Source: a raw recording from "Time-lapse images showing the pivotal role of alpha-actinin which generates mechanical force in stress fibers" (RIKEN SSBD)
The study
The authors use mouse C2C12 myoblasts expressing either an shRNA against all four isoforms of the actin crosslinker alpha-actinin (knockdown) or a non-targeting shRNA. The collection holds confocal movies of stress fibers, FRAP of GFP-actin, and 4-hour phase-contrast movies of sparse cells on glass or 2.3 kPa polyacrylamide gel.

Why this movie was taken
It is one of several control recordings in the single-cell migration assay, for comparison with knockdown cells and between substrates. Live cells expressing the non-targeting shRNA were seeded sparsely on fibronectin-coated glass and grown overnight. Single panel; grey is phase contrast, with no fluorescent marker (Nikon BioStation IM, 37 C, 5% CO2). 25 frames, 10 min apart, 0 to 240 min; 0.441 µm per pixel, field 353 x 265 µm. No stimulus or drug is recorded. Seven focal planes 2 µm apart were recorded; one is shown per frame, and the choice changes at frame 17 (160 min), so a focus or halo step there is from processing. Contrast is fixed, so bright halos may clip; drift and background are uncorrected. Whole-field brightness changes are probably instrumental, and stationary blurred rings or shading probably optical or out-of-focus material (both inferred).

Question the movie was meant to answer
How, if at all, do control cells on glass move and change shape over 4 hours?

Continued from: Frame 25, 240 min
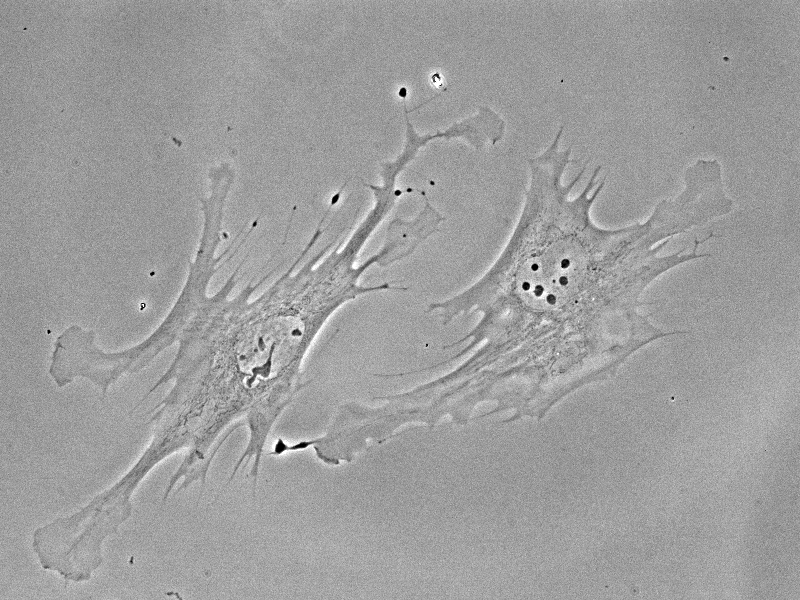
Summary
The two control myoblasts behave as mechanically balanced systems. Actin-driven fans spread on fibronectin, narrow into arms, then often collapse into dense knots, strands or retraction fibers, probably when adhesions fail under myosin tension. New fans often regrow along the same tracks.

The elongated cell's nucleus shifted toward its lobed end from 20 until about 80 min, turned back toward the long process by 100-120 min, then stalled. Its neighbour's nucleus glided about 8 µm in the first 30 min, reached about 11 µm from its start by 110 min and then drifted partly back. The neighbour built a biased lamella at 80-100 min, lost it by recoil at 110 min, rebuilt that edge, and lost a prong again by 190 min. Its opposite arm reached the elongated cell, slid along it from about 140 to 190 min, condensed to a strand by 220 min and re-spread by 240 min.

After 160 min, arms of both cells extended and retracted by tens of µm, while nuclei moved only about 1-3 µm per interval. One fan hauled a speck off its fixed place on the glass some 20 µm toward the cell body (170-220 min), so these protrusions pull as well as push. Neither cell fused, divided or chose a lasting front; force balance is inferred, because adhesions and tension were not imaged.

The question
These controls change shape continually but travel little. Comparing 0 and 240 min, net nuclear displacement is about 6-8 µm for the elongated cell and 6 µm for its neighbour, against specks away from the cells that do not shift. Each wandered further than that: about 14 µm and 11 µm at most. The elongated cell's reversal shows between 0, 60 and 120 min. Protrusion turnover is clear at 60, 120, 170 and 240 min.

The movie answers clearly for these two cells, but only partly for control cells generally: there are two cells, which touch from 80 min, and 10-min sampling misses fast edge dynamics. Other control recordings of the assay show the same arm turnover, yet some of their cells travel roughly 20-50 µm net, so this pair seems to lie at the slow end. It cannot show alpha-actinin's role or a substrate effect without the knockdown and gel recordings.

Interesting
1. The elongated cell's rod-like nucleolus becomes a triangular mass between 90 and 100 min, just as the nucleus reverses, and joins a smaller nucleolus by about 210 min to leave a branched mass in a bulge of the nuclear edge; its neighbour's nucleoli stay round. Fusion is likely for the second step, since fused nucleoli take hours to round up in other cells (PMC6879204); nuclear strain may drive the first. The changes are clear, though focus affects detail after 160 min; the cause is uncertain. Image fibrillarin and a lamin, with and without blebbistatin.

2. Lamella repeatedly re-spreads along retraction fibers (60, 150, 220 min), and some beads are reabsorbed, while one beside the long process persists from 90 to 240 min, creeping inward. Fibers may keep integrin adhesions as a spatial memory. Persistent beads could instead be migrasomes, vesicles rich in integrin α5β1 that form on such fibers in other cells (PMC5674152), though creeping does not fit their usual immobility. I am moderately confident in the guidance. Image paxillin, active integrin and TSPAN4, or sever fibers by laser and see whether regrowth loses its route.

3. The neighbour's arm slides along the other cell without prompt recoil, later leaving a knot tethered at the contact (240 min). This could be weak contact inhibition or early cadherin adhesion between myoblasts. My confidence is low, from one encounter. Image N- or M-cadherin, and compare collapse rates of touching and free arms.

